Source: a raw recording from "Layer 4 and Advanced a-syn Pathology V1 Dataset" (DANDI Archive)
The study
Alpha-synuclein preformed fibrils, which seed Lewy-like aggregates, were injected into mouse primary visual cortex (V1), and neuronal calcium was imaged there in vivo months later. The collection follows layer 4 activity at 3-6 months and another mouse line at an advanced stage. The file does not say whether this mouse got fibrils or was a control.

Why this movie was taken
It is one of many runs, not chosen for what it shows. A live Scnn1a-Cre:GCaMP8s mouse, 6 months after injection, is imaged by two-photon in V1 during a run labelled DG, read as drifting gratings; stimulus times are not stored. GCaMP8s, mainly in layer 4 excitatory neurons, brightens when they fire; it does not label aggregates. Left: fluorescence, fixed contrast. Right: same field, dF/F above each pixel's 30th percentile in this clip, black 0% to white +86%; fine speckle is noise, embossed edges are tissue motion. Raw imaging was 10 Hz; 4 frames are averaged, so 0.4 s per frame, 150 frames, 0 to 59.6 s, cut from inside a longer run (raw frames 813-1412 of 1500). Frames were rigidly aligned, smoothed and downsized; bleaching is uncorrected. Scale not recorded; orientation may be rotated or mirrored.

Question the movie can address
Which cells change in calcium signal during the run, when and where, and are any changes shared between cells?

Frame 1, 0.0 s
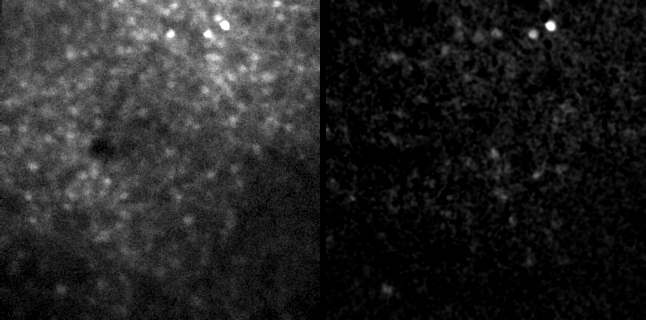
These are layer 4 excitatory neurons in the visual cortex of a live mouse, the main cortical recipients of visual input from the thalamus. When such a neuron fires, calcium enters through voltage-gated channels, GCaMP8s binds it and brightens, and the signal fades as calcium is pumped out. In V1 generally, drifting gratings drive cells according to orientation and direction, so neurons with similar tuning can rise together, while arousal and locomotion can shift many at once. This run can show which cells rise and whether they do so together, but without stimulus times or the mouse's treatment it cannot assign a cause or test for synuclein pathology.

At the start, activity is sparse. Two neighbouring cells stand well above their own baselines, the brighter one strongly, so both had probably fired shortly before or during this 0.4 s. A third bright cell close by shows only a weak rise, so its brightness mostly reflects high resting fluorescence, from strong expression or steadily raised calcium. Most other somata sit near baseline in a diffuse glow, probably neuropil and out-of-focus cells. The round dark gap is probably a blood vessel, which lacks the indicator. The dim flank may reflect weaker expression or shading, so silence there is harder to judge.

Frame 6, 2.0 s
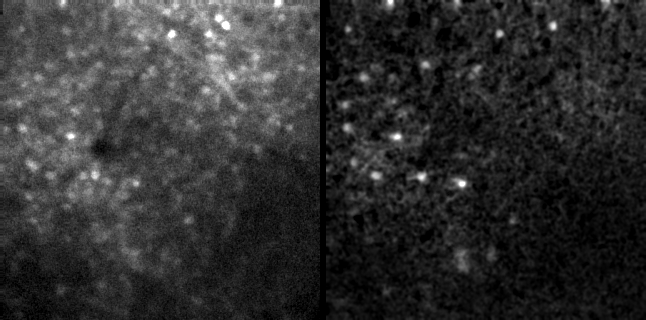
A second, dispersed set of layer 4 neurons is recruited here while the first pair quiets. It starts nearly together: within the first 0.4 s about six scattered cells rise, most strongly one beside the presumed vessel and another on its far side, which both stay high to 2.0 s. A cell between them starts in the same step and is strong by 1.2 s, a fourth follows by 1.6 s, and weaker cells join along that flank. The shared first step suggests common input, visual or internal; the later joiners would then differ in tuning or threshold. GCaMP8s signals from brief firing usually fade within about a second, so the plateaus probably reflect continued spiking.

In the original cluster, the brighter cell has fallen partway and its partner is much weaker. The neighbour I took as mostly bright at rest rises from 0.4 s, so it is active too. A diffuse rise, strongest around the newly active cells but present across the field, probably comes from neuropil. One spot at the field edge climbs over several steps and stays raised, so it is probably an active cell; others there may be cells shifted into view by tissue motion.

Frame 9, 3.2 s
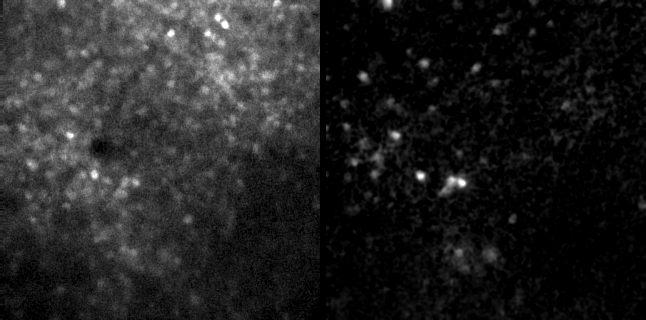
The active layer 4 set narrows and becomes more local. Beside the far-side cell, which stays strongly raised, a faint signal at 2.0 s builds over each step into a second bright body with a tail by 3.2 s. This is probably one or two adjoining somata joining in, perhaps with a dendrite, since the fluorescence shows separate bodies there. The nearby middle cell stays compact, so motion alone is an unlikely explanation. Neighbours can share thalamic input or tuning, but the delay of about a second suggests different drive or threshold.

The middle cell holds its plateau and gains slightly over its surroundings by 2.8 s, while the cell beside the vessel drops partway and then levels off. Both probably keep spiking, at different rates. A weaker cell on that flank fades, and the original pair falls close to baseline. The diffuse signal also declines, consistent with less neuropil activity; slight tissue movement occurs over these steps and could contribute. These divergent courses argue against one shared, field-wide rise.

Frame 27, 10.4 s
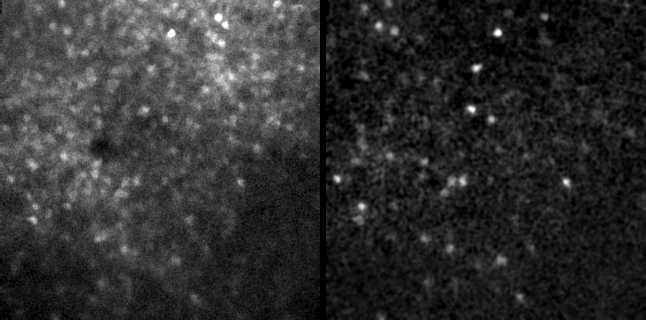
Activity passes to different layer 4 neurons over these seven seconds, mostly one or two at a time. The tail beside the far-side pair resolves by 4.4 s into a compact third body, so it was more likely another soma than the dendrite I suggested. All three stay raised for seconds, unevenly, and have lost a third or more of their signal by 10.4 s. Their overlap fits shared input or tuning, though signal spilling between touching cells could exaggerate it.

The cell beside the vessel fades to near baseline by 6.8 s, while the middle cell falls by about half, rises again at 8.0 s, then fades, which suggests a second bout of firing. Across the vessel from the trio, one cell jumps from near baseline at 5.2 s, in the same 0.4 s step as a cell on the opposite flank, while the diffuse signal stays flat. Another cell across the vessel strengthens more slowly; all three remain raised to 10.4 s, probably through repeated spiking. A cell already bright at rest joins by 8.0 s. At 10.4 s a neuron in the dim flank rises, showing that region is not wholly silent. Successive gratings could recruit such sets, but so could ongoing activity.

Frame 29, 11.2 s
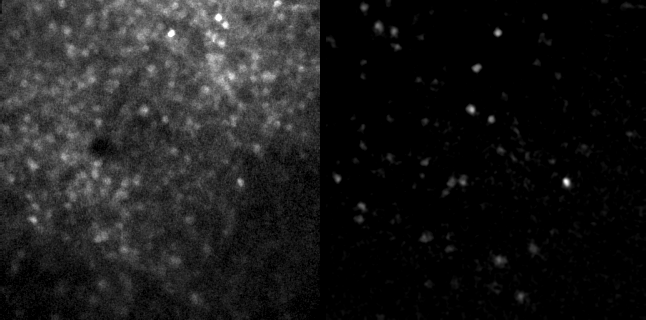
The layer 4 cells recruited earlier stay active, while a field-wide drop in signal now overlies them. By 11.2 s the diffuse signal between somata falls below its own baseline almost everywhere, by nearly a fifth from its level at 10.4 s. It falls about in proportion to local brightness, while the fine pattern of quiet cells stays the same. Quieting of neuropil, as shared input falls, therefore explains it better than a shift in imaging depth, which should exchange one set of cell bodies for another, although a small shift or a general change in brightness is not excluded. The weak, broadened bodies left across the field are probably somata that stand out because the signal around them has fallen. Bleaching would be too slow.

The neurons across the vessel and the bright-at-rest cell remain above baseline but weaken together by 11.2 s, so that shared decline cannot be read simply as less firing. A cell on the opposite flank drops sharply by 10.8 s, before most of the field-wide fall, which better fits its own transient decaying.

The dim-flank neuron does the reverse: it strengthens to 10.8 s and stays high, becoming the strongest responder. Continued spiking probably explains this.

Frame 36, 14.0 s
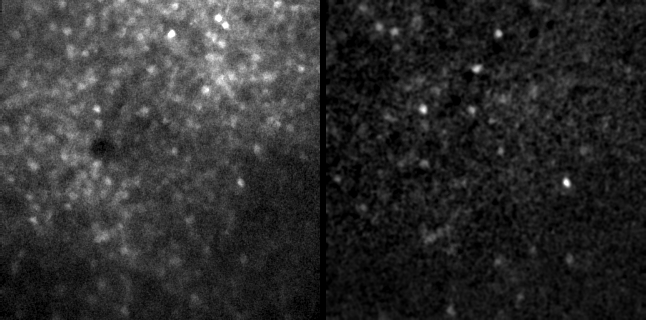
A layer 4 neuron close to the vessel joins the active set, while the field-wide drop reverses. It is faint at 12.8 s, jumps by 13.2 s and stays high to 14.0 s, a fast rise and plateau that fit a burst followed by continued spiking. Weaker neighbours and the diffuse signal around it rise too, perhaps through shared local input, before the diffuse rise spreads across the field by 14.0 s.

As the diffuse signal returns, many of the weak, broadened cell bodies sink back into it. The fine pattern of quiet cells is the same before, during and after the drop, so recovering neuropil activity explains this better than tissue moving in depth and back.

Clear responders diverge on top of this. The bright-at-rest cell surges at 12.0 s, then eases but stays raised, probably after renewed firing. Across the vessel, one neuron decays to about half its earlier level, while another dips and recovers by 14.0 s. The dim-flank neuron also weakens, then strengthens again, probably through renewed spiking.

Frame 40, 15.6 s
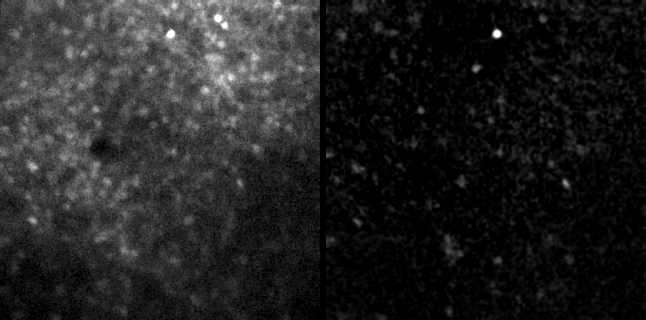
Firing becomes concentrated in the bright-at-rest layer 4 neuron while most of the active set quiets. It surges between 14.4 and 14.8 s and stays near or beyond the display limit to 15.6 s, probably a fresh burst followed by sustained spiking. It holds as its surroundings darken, so a general rise or broad neuropil signal cannot explain it.

The neuron close to the vessel drops by 14.4 s, then trails off, and the dim-flank neuron declines over the same period. Both start falling before most of the field-wide loss, which suggests spiking slowed and calcium was being cleared. Across the vessel, one neuron stays raised but eases, while the other holds to 14.8 s, weakens at 15.2 s and nearly disappears by 15.6 s.

That last step coincides with a second, shallower fall in diffuse signal and a slight sideways movement of the tissue, so reduced shared input or movement could contribute. The different onsets and decays still argue against one common drive.

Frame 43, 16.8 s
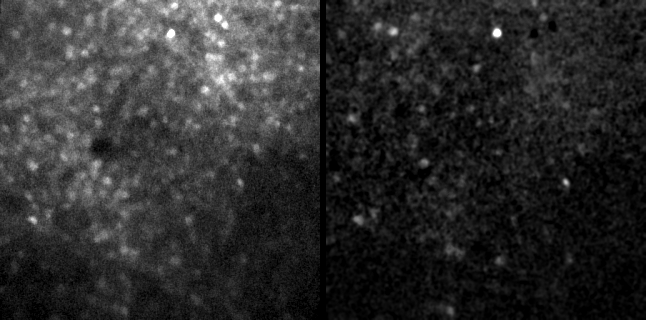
The bright-at-rest layer 4 neuron stays near or beyond the display limit throughout, probably through continued spiking, while other cells become active ahead of a diffuse recovery. A cell immediately beside the presumed vessel is near baseline at 16.0 s, appears by 16.4 s and strengthens slightly by 16.8 s. A cell far across the field from it rises over the same steps. Both begin before the general rise, so their onsets probably reflect their own firing. The neuron at the edge of the dim flank dips at 16.0 s and recovers by 16.8 s, too modestly to identify renewed spiking.

The diffuse signal stays low to 16.4 s, then rises in one 0.4 s step across much of the field, more in brighter tissue. Returning neuropil activity probably explains it. Small spots in the original cluster stay at or below baseline, so the rise is not uniform, although a sideways shift at 16.0-16.4 s could also make such spots. Without stimulus times, a new grating remains only a possibility.

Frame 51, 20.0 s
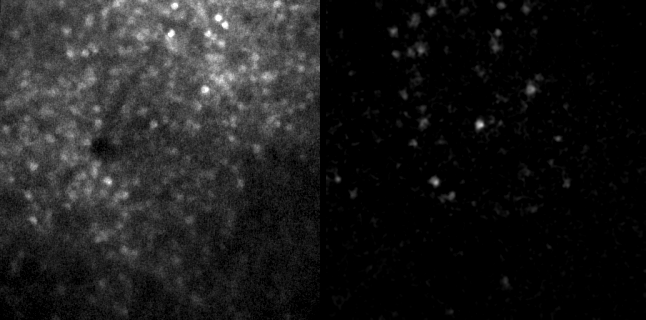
The bright-at-rest layer 4 neuron ends its long bout of firing as others take over one after another. It stays near the display limit to 17.2 s, then declines stepwise to about half that level by 19.6 s, before the next field-wide drop, so this probably reflects slowing spikes and calcium clearance. The dim-flank neuron also fades by 18.0 s.

One cell on the far side of the vessel is up at 17.2 s and declines over the next second or so, as a brief burst would. A neuron in mid-field is barely raised at 18.8 s and strong by 19.6 s, probably from abrupt firing, while one toward the original cluster climbs more gradually. Another near the vessel builds from 18.4 s. These staggered onsets suggest distinct drives or thresholds.

At 20.0 s the diffuse signal drops almost everywhere. The fine pattern of quiet cells does not change with it, so quieter neuropil is a likelier cause than a depth shift. The near-vessel neuron loses little of its excess over its surroundings, fitting continued spiking.

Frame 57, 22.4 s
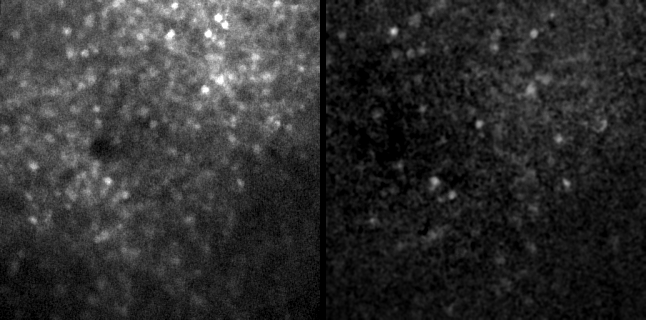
The mid-field layer 4 neuron ends its bout as a new, scattered set becomes active. It stays strong to 21.2 s, then declines stepwise to a modest signal by 22.4 s. Its surroundings brighten over the same steps, so the decline probably reflects slowing spikes and calcium clearance.

On the vessel's side of the field, a distant cell jumps by 20.8 s, peaks near 21.2 s and stays raised, as after a burst with some continued firing. A cell in the original cluster rises over the same steps and holds. The shared timing could mean common drive, but the near-vessel neuron and its neighbour also recover from a dip then, as diffuse signal returns.

That return is stepwise and uneven, starting on the side away from the vessel. The tissue stays almost still over these steps and the fine pattern of quiet cells is unchanged, so regional neuropil activity is the likelier cause. The modest rises near the dim flank by 22.4 s coincide with the general increase and are less certain as spiking.

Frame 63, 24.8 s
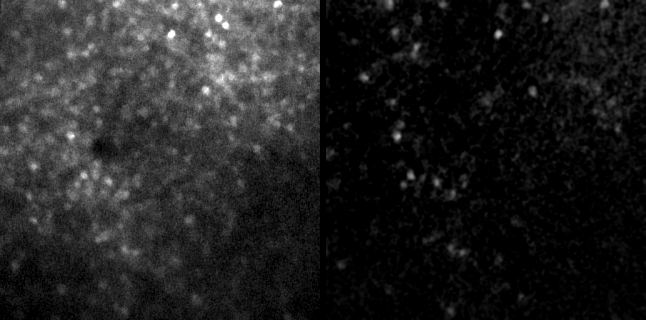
A new burst of layer 4 firing begins around the vessel as the previous responders wind down. The mid-field neuron nearly reaches baseline by 23.6 s, ending its bout, and the distant cell on the vessel's side also fades. At 24.0 s a cell next to the near-vessel neuron jumps, and another on the vessel's flank, the same cell beside the vessel that was active at the start, begins to rise and peaks at 24.4 s. Several weaker cells, including some near the far edge of the field, rise in the same 0.4 s step. Coincident onsets in about six scattered cells suggest a shared drive, such as a grating or an internal event, though some chance coincidence is possible. Diffuse signal rises around the first cell too, perhaps as local neuropil becomes active.

The strongest of these weaken by 24.8 s, also relative to their surroundings, so slower spiking probably contributes, although diffuse signal falls sharply in that step. Another bright neuron, far from the vessel, instead strengthens from 24.0 s and largely holds through that drop, which points to its own continued spiking. The diffuse loss is uneven, sparing part of the side farthest from the vessel, so one uniform cause is unlikely.

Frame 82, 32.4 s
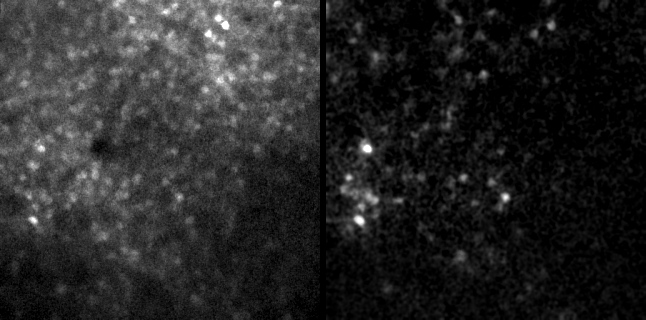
Some of the layer 4 neurons active in the first seconds are recruited again, before firing moves out along the vessel's flank. At 25.2 s the cell beside the vessel strengthens again and two of the far-side trio jump in the same step; all weaken by 28 s. Return of the same cells after 15-25 s suggests that a related input, or shared circuitry, recruits them. The bright neuron far from the vessel has largely faded by 27.2 s, as expected once spiking slows and calcium is cleared.

From 27.6 to 29.2 s the diffuse signal stays low across the field, the longest such spell so far, so fewer inputs were probably active. Against that dark field a soma at the far-side trio strengthens by 28.8 s, and a cell in the brightest cluster peaks then. Both probably fired on their own.

The outer-flank group is active from about 27 s. One member rises from 29.6 s, stays raised through a diffuse drop at 31.2 s and surges at 31.6 s; a second jumps at 32.0-32.4 s, and a neuron across the vessel near the dim flank climbs over the same steps. Their rises far exceed the modest diffuse recovery. Shared drive could link them, but they do not start together. Blurred, shifting shapes in the group make its weaker members less certain.

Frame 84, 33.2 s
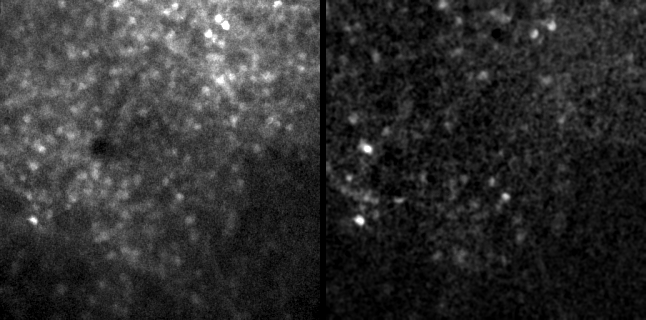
The two strongest layer 4 neurons on the outer vessel flank keep their calcium high to 33.2 s while most of their weaker neighbours fade, so the burst narrows to a few cells. One holds near its peak and the other eases only slightly, more persistent than a single brief burst would usually be, so both probably keep spiking. The neuron near the dim flank holds to 32.8 s and then falls, probably as its spiking slows and calcium is cleared. These different decays suggest that any drive shared at onset did not keep the cells together.

Diffuse signal rises from 32.8 s, mainly on the side away from the vessel, while the weaker flank cells decline. Regional neuropil activity could explain this, but so could uneven tissue movement, as in the earlier recovery from that side. In the brightest cluster, one cell strengthens modestly by 33.2 s, probably firing, though the diffuse rise and slight motion make this less certain.

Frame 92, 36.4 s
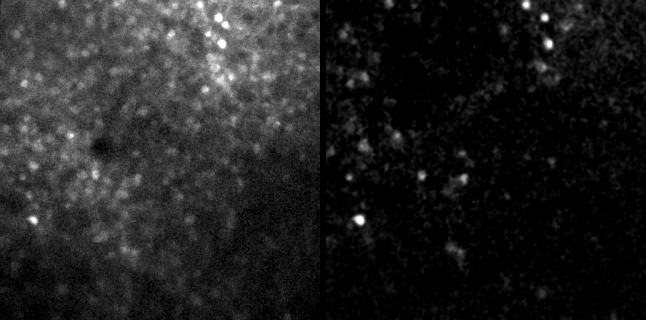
Firing in the layer 4 population moves to the brightest cluster from 35.6 s, while one outer-flank neuron starts a second bout. Of the two persistent flank cells, one fades almost steadily, probably as spiking slows and calcium is cleared. The other falls by about a third to 35.2 s, then surges in one step at 35.6 s and holds, which suggests renewed spiking. A third member of that group peaks near 34.8 s and fades.

In the brightest cluster, a cell at its border rises by 34.4 s and decays within about a second, as after a brief burst. Two others begin to rise at 35.2 s and jump by 35.6 s, and a third surges at 36.0-36.4 s. The first two and the distant flank cell's rebound share one 0.4 s step, which suggests common drive, visual or ongoing; the third cell's delay shows it does not reach all cells alike.

Two cells near the vessel, both active at the start of the movie, build more gradually from about 34.4 s. Diffuse signal drops sharply at 36.4 s, probably from quieter neuropil, yet the strongest responders hold or strengthen, favouring their own firing.

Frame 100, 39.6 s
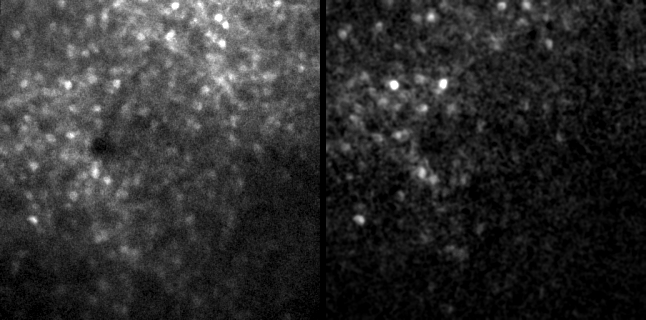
A new burst of layer 4 firing starts near the vessel at 39.6 s, after the previous set winds down unevenly. In the brightest cluster, one cell that had surged loses most of its signal by 38.8 s, another eases, and a third stays high to 38.8 s and declines only afterwards, so their spiking probably ends at different times. The outer-flank neuron eases but stays raised. Near the vessel, the cell beside it stays raised while the middle cell and two of the far-side trio strengthen to about 37.6 s and then weaken by 39.2 s. This is the third time that these cells are raised over the same period, which fits shared input or tuning. A cell bordering the dim flank is up at 38.0-38.4 s and gone by 39.2 s, as after a brief burst.

Two separated neurons on the vessel's brightest-cluster side both appear at 39.2 s and reach very strong signals at 39.6 s. In that second step about five weaker cells also start, the near-vessel cell rebounds with a neighbour, and diffuse signal rises around them. This near-synchrony suggests shared input, perhaps a grating or ongoing activity. The diffuse rise is regional, so local neuropil could contribute, though uneven tissue movement remains possible. Neither readily explains the two strong, compact jumps.

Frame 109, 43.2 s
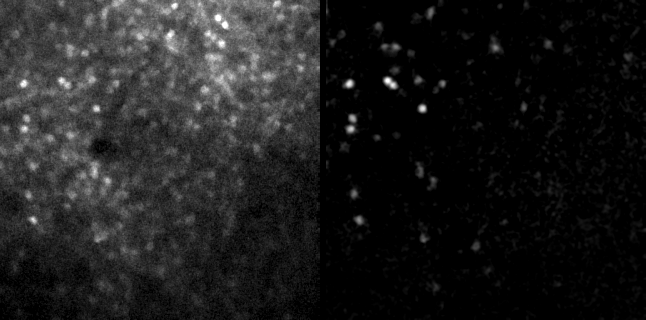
The burst begun at 39.6 s grows into a relay, as more layer 4 neurons on the vessel's flank join and several keep firing. Of the two cells that jumped together, one declines gradually, keeping more than half of its peak rise to 42.4 s, while the other holds near its peak; both probably keep spiking, at different rates. A touching partner of the second builds from about 41.2 s and matches it by 42.4-42.8 s, probably a separate soma with its own onset. A neuron between the original two and the vessel climbs to a strong plateau by 40.8 s. Farther out, one cell surges by 40.8 s, and its neighbour and another follow by 41.6 s. The near-vessel pair fades meanwhile.

The diffuse signal climbs with this recruitment, by about a fifth on the burst's side of the vessel and much less in mid-field until 42.0 s, as expected if local neuropil is active. Such staggered recruitment fits one shared input reaching cells with different tuning or thresholds, or local recurrent excitation; these frames cannot separate them.

By 43.2 s diffuse signal collapses almost field-wide, with the fine pattern of quiet cells unchanged, so quieter neuropil is likelier than a depth shift. The main responders still stand out clearly, so their calcium remains raised; most of their dimming follows the general loss and cannot be read as slower spiking.

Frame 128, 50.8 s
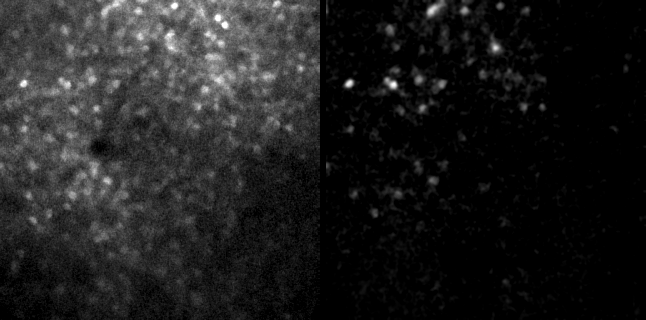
Firing persists in a small core of layer 4 neurons on the vessel's flank while the rest of the relay drops out and new cells appear elsewhere. The outermost flank cell is nearly quiet by 45.6 s, two others fade at different rates by 49.6 s, and the neuron nearer the vessel declines slowly, probably as spiking slows and calcium is cleared. Within the touching pair, one partner leads to 45.6 s. At 47.2 s the other jumps from modest to very strong in a single step and then leads. The diffuse signal is near its low point in that step, so this is probably a fresh burst in a separate soma, not returning focus or neuropil.

A cell at the field edge beyond the brightest cluster is strong from 47.2 to 49.6 s. One nearer the dim flank rises by 48.4 s, peaks again at 49.6 s and then falls. By 50.8 s, a cell beside the cluster has sharpened out of a diffuse rise and another edge cell has surged, probably from new firing.

Diffuse signal swings up and down every two seconds or so, with lows near 43.6, 45.6, 46.8, 48.8 and 50.8 s, while the core cells follow their own courses. Fluctuating neuropil input could produce this; the size of the falls varies across the field, so a uniform drive fits poorly.

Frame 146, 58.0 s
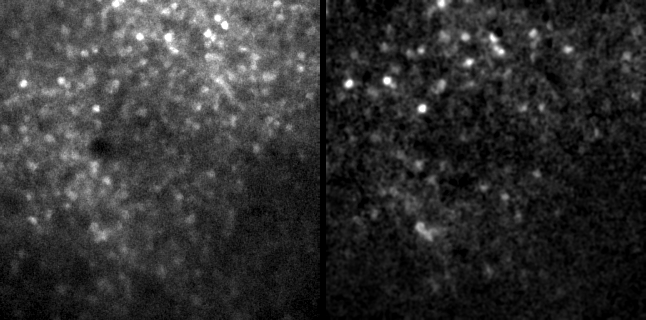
A second layer 4 burst builds by 56.8 s after the flank core winds down. The edge cell and the cell beside the cluster fade by 52.0-53.2 s, probably as spiking slows and calcium clears. Two neurons bordering the dim flank jump together at 52.0 s, then weaken. At 52.4-52.8 s the diffuse signal falls to its lowest point of the movie, then rebounds in one 0.4 s step, in proportion to local brightness, as if shared input to the neuropil paused and returned. In that rebound a compact soma next to the touching pair jumps and decays over about two seconds, and a pair in the brightest cluster rises, one member outlasting the other; these exceed the general recovery, so they probably fired. Diffuse signal collapses again at 55.6 s.

Between 55.6 and 56.8 s, the persistent flank cell, one of the touching pair and a near-vessel cell surge together, with others near the cluster, and hold to 58.0 s. The surging partner is the weaker one at 50.8 s, again suggesting separate firing. Shared drive is plausible; these compact rises far exceed the diffuse recovery, though a bright-dark edge on one cluster cell suggests motion. Most of these flank cells also fired in the burst from 39.6 s. A small group beyond the vessel joins only by 58.0 s, so recruitment is not fully synchronous.

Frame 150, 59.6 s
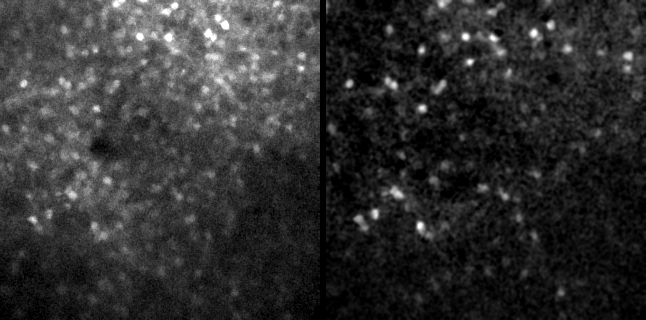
The second layer 4 burst spreads to new cells while its first responders decline at different rates, and more cells are raised at 59.6 s than in any earlier frame. The persistent flank cell fades most by 59.6 s and the near-vessel cell eases more slowly, probably as spiking slows and calcium is cleared. Within the touching pair, the leading partner weakens while the other strengthens until they match, again supporting two separately firing somata. A two-lobed body between the near-vessel cell and the brightest cluster also builds to 59.2 s, probably two adjoining cells; one lies where the second strong responder of the 39.6 s burst was, so that cell has probably been recruited again.

One cell in the cluster strengthens by 58.8 s and holds. Beyond the vessel, the small group strengthens and widens from 58.8 s, with another compact member appearing at 59.6 s. Such staggered recruitment fits shared input reaching cells with different tuning or thresholds, or local recurrent excitation. Two cells at the far field edge sharpen at 59.6 s although diffuse signal falls, so they have probably begun firing too. The clip ends mid-burst, leaving its duration and cause open.

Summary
Layer 4 excitatory neurons in V1 receive thalamic visual input. When they fire, calcium enters and GCaMP8s brightens; the signal decays as calcium is cleared. Here, firing passed through small, changing sets of cells. One pair was up at 0.0 s; about six scattered cells, led by two beside and beyond the presumed vessel, rose within the next 0.4 s. From 5.2 to 14.0 s, cells across the vessel and a dim-flank neuron took over, then one bright-at-rest neuron fired strongly at 14.8-17.2 s. Briefer bouts followed, with near-coincident onsets at 24.0, 25.2 and 35.6 s and a looser group at 31.6-32.4 s. Larger bursts began at 39.6 s, when separated cells jumped together and others joined until 42.4 s, and by 56.8 s, with recruitment continuing at the end. Many plateaus lasted seconds, probably through continued spiking. Diffuse signal repeatedly fell and recovered over much of the field. The fine pattern of quiet cells stayed the same through the large drops, so fluctuating neuropil activity explains them better than changing focus, although other general brightness changes are possible.

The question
The movie answers it partly. Of about 150 sites that brighten at some time, 3 are clearly raised at 0.0 s and 34 at 59.6 s. The active place changes: a dim-flank neuron is strong at 14.0 s, scattered cells are up at 22.4 s, vessel-flank cells dominate at 39.6 s, and many separate cells are raised at the end. Some changes are shared: onsets cluster in time more than when each cell's trace is shifted at random, best seen at 0.4, 24.0 and 39.6 s, but later recruitment is staggered and decays differ. Other runs in the dataset without gratings show similar clustering and equally large diffuse swings, so shared changes alone do not show visual drive. Field-wide changes, as at 11.2, 20.0, 43.2 and 52.8 s, cannot be read simply as firing of the visible cells. The movie cannot establish tuning or any effect of synuclein.

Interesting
1. Two sets of cells recur. The cell beside the vessel and members of the far-side trio are raised at 0.4-5 s, 25-27 s and 36-39 s; vessel-flank cells are raised from 39.6 to 50 s and again from 56 s. They could be co-tuned or recurrently connected; in layer 2/3, V1 ensembles can persist for weeks [PMC8376248]. Confidence is good for reuse, low for the cause. Stimulus times and the full run would test it.

2. Touching neurons fire differently: one partner leads to 45.6 s, the other jumps at 47.2 s while diffuse signal is low, and the lead switches again around 56 s. Neighbours may differ in tuning or threshold. Confidence is moderate, since their signals overlap. Higher zoom, source separation and tuning curves would help.

3. A small part of the diffuse signal repeats about every 4.0 s, with many peaks near 2.0, 10.4, 14.0, 18.4, 22.4, 26.0 and 30.0 s. All four grating runs examined, from three mice, share this period, neither spontaneous run does, and another run of this mouse has the same timing relative to its start. It may therefore follow the stimulus cycle: gratings strongly modulate V1 neuropil [PMC5519560]. In this run the rhythm is about as large in dim tissue as in bright, so stray screen light is an alternative. It is weak here alone, individual cell onsets do not follow it detectably, and the deepest drops exceed it. Confidence in stimulus locking is moderate, in a neural source low. The stimulus log and a run with the light path blocked would separate these.

